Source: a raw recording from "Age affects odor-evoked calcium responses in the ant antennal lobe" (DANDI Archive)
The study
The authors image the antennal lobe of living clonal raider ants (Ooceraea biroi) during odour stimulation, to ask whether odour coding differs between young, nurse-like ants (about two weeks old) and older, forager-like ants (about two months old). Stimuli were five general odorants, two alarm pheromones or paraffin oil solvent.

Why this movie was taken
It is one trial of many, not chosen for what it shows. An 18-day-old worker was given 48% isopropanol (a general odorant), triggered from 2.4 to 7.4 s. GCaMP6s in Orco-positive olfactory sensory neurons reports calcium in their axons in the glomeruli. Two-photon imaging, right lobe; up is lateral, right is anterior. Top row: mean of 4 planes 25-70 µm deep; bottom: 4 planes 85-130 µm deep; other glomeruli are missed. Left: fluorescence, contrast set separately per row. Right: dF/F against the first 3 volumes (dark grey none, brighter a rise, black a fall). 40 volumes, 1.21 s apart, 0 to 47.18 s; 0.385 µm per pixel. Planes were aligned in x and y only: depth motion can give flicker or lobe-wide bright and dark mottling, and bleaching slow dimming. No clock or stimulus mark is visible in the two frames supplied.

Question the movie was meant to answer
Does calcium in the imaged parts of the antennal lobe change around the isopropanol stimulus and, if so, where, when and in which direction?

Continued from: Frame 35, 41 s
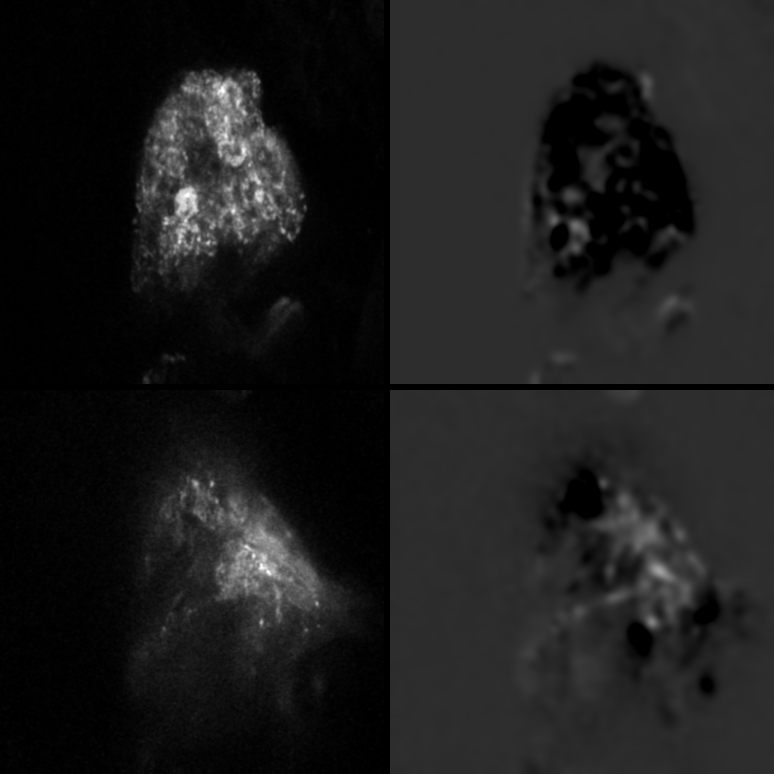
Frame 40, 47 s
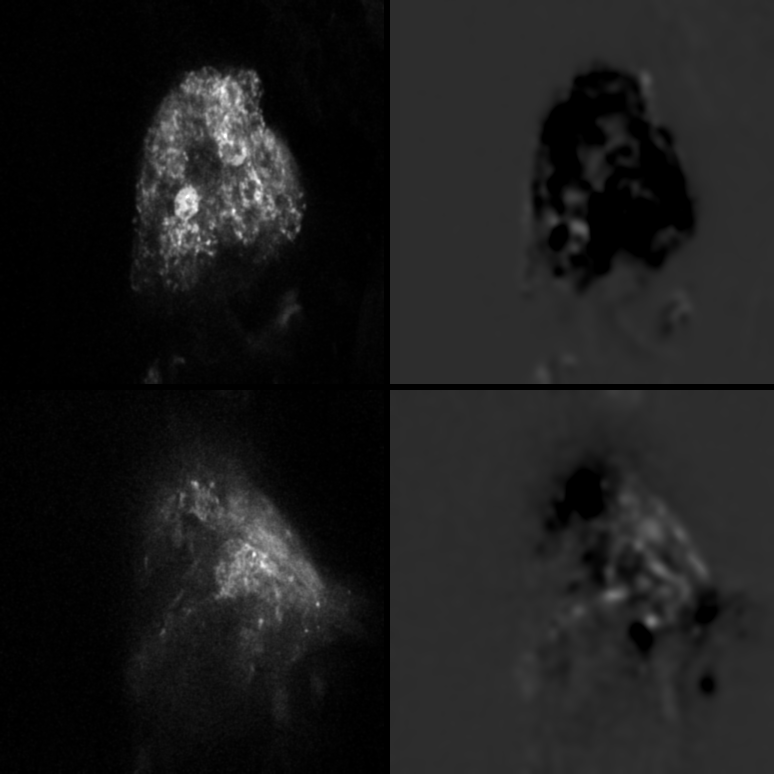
The antennal lobe makes one more brief depth excursion, and its sensory axons show no new odour response almost 40 s after isopropanol should have ended. At 42 s a broad dark rim opens along the deep anterior-lateral border while the shallow standout glomerulus shows a ringed outline; the deep structure then resembles the displaced volume at 2 s. By 44 s the rim has closed and the earlier deep pattern is back almost exactly, too faithful a return for axons losing and regaining calcium. A thin rim recurs at 45 s. By 47 s the deep band is dimmer and more finely streaked, and the deep average lies slightly below its pre-odour level, fitting recovery plus drift and bleaching.

The lateral cluster stays dark and the shallow lobe mottled, so neither shows clear inhibition. Across the trial, the odour response is the rise that begins by 5 s, led by the deep lateral terminals, fills most of the deep lobe, includes a weaker rise in many shallow glomeruli, and subsides over roughly 20 s after the odour. Movement distorts its exact peak at 8 s and the detailed pattern, but not its direction or overall course.

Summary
Olfactory sensory neurons in the antenna send axons into antennal-lobe glomeruli; when odour makes them fire, calcium enters their terminals and GCaMP6s brightens. Here it reports sensory input, not lobe output. At 0 s the terminals show only resting, uneven fluorescence. By 5 s, about two seconds after the isopropanol trigger, calcium rises across the lobe, led by a deep lateral cluster (about 70%). By 7 s the deep lobe is up about 90%, through the anterior-lateral band, medial and posterior-medial neuropil; a brief movement lifts this to about 120% at 8 s. Shallow glomeruli rise by about 20% overall, more laterally. The deep signal stays near 90% until 12 s, halves by about 19 s and is near its starting level from about 30 s; the lateral cluster declines first. The lobe shifts in depth repeatedly, most at 28 s, but that jolt barely changes the deep average. Later the shallow lobe and lateral cluster fall below baseline, fitting bleaching plus displacement.

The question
Yes. Calcium very probably rises in the deep antennal lobe, and more weakly in many shallow glomeruli, starting by 5 s and outlasting the odour by many seconds. The deep fine structure is preserved while brightness climbs from 4 to 7 s, and again while it falls from 10 to 18 s, so movement is not the main cause. Another isopropanol trial of this ant and trials of two other young ants show the same broad deep rise and slow decay, whereas ethylpyrazine in this ant gives little. The slow decay exceeds typical GCaMP6s kinetics; lingering odour or prolonged firing is likely, and ant projection neurons can also return slowly after an odour (PMC2841603). Movement leaves the exact peak and the activity of single glomeruli uncertain. No clear inhibition is shown: the shallow lobe of this ant dims as much in the ethylpyrazine trial. A solvent trial was not compared, so a response to the air pulse itself is not formally excluded.

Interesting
1. The lobe moves at 2 s, before the response, at 8 s, and repeatedly from 28 s, and a process outside it switches between bent (0, 29 s) and straight (8 s). Muscle or gut activity could drive both. The coupling is fairly clear, its cause unknown, and the timing argues against odour as the only trigger. Compare movement onset across odour and solvent trials with simultaneous behavioural video.

2. The standout shallow glomerulus does not brighten while its neighbours rise, and later dims only about 12% when the shallow lobe loses about 27%. Its neurons probably carry a receptor insensitive to isopropanol; its high resting signal may reflect denser axons, more indicator or higher resting calcium. Moderate confidence for the missing response, low for the cause. Test with other odours and a calcium-independent label.

3. The deep lateral cluster brightens first, decays first and ends about 40% below baseline. It also ends dark in this ant's other isopropanol trial but not with ethylpyrazine, so bleaching alone is unlikely. Lasting displacement is possible, and so is lowered resting calcium after strong firing. Low confidence. Repeat trials with three-dimensional registration and a second structural fluorophore.

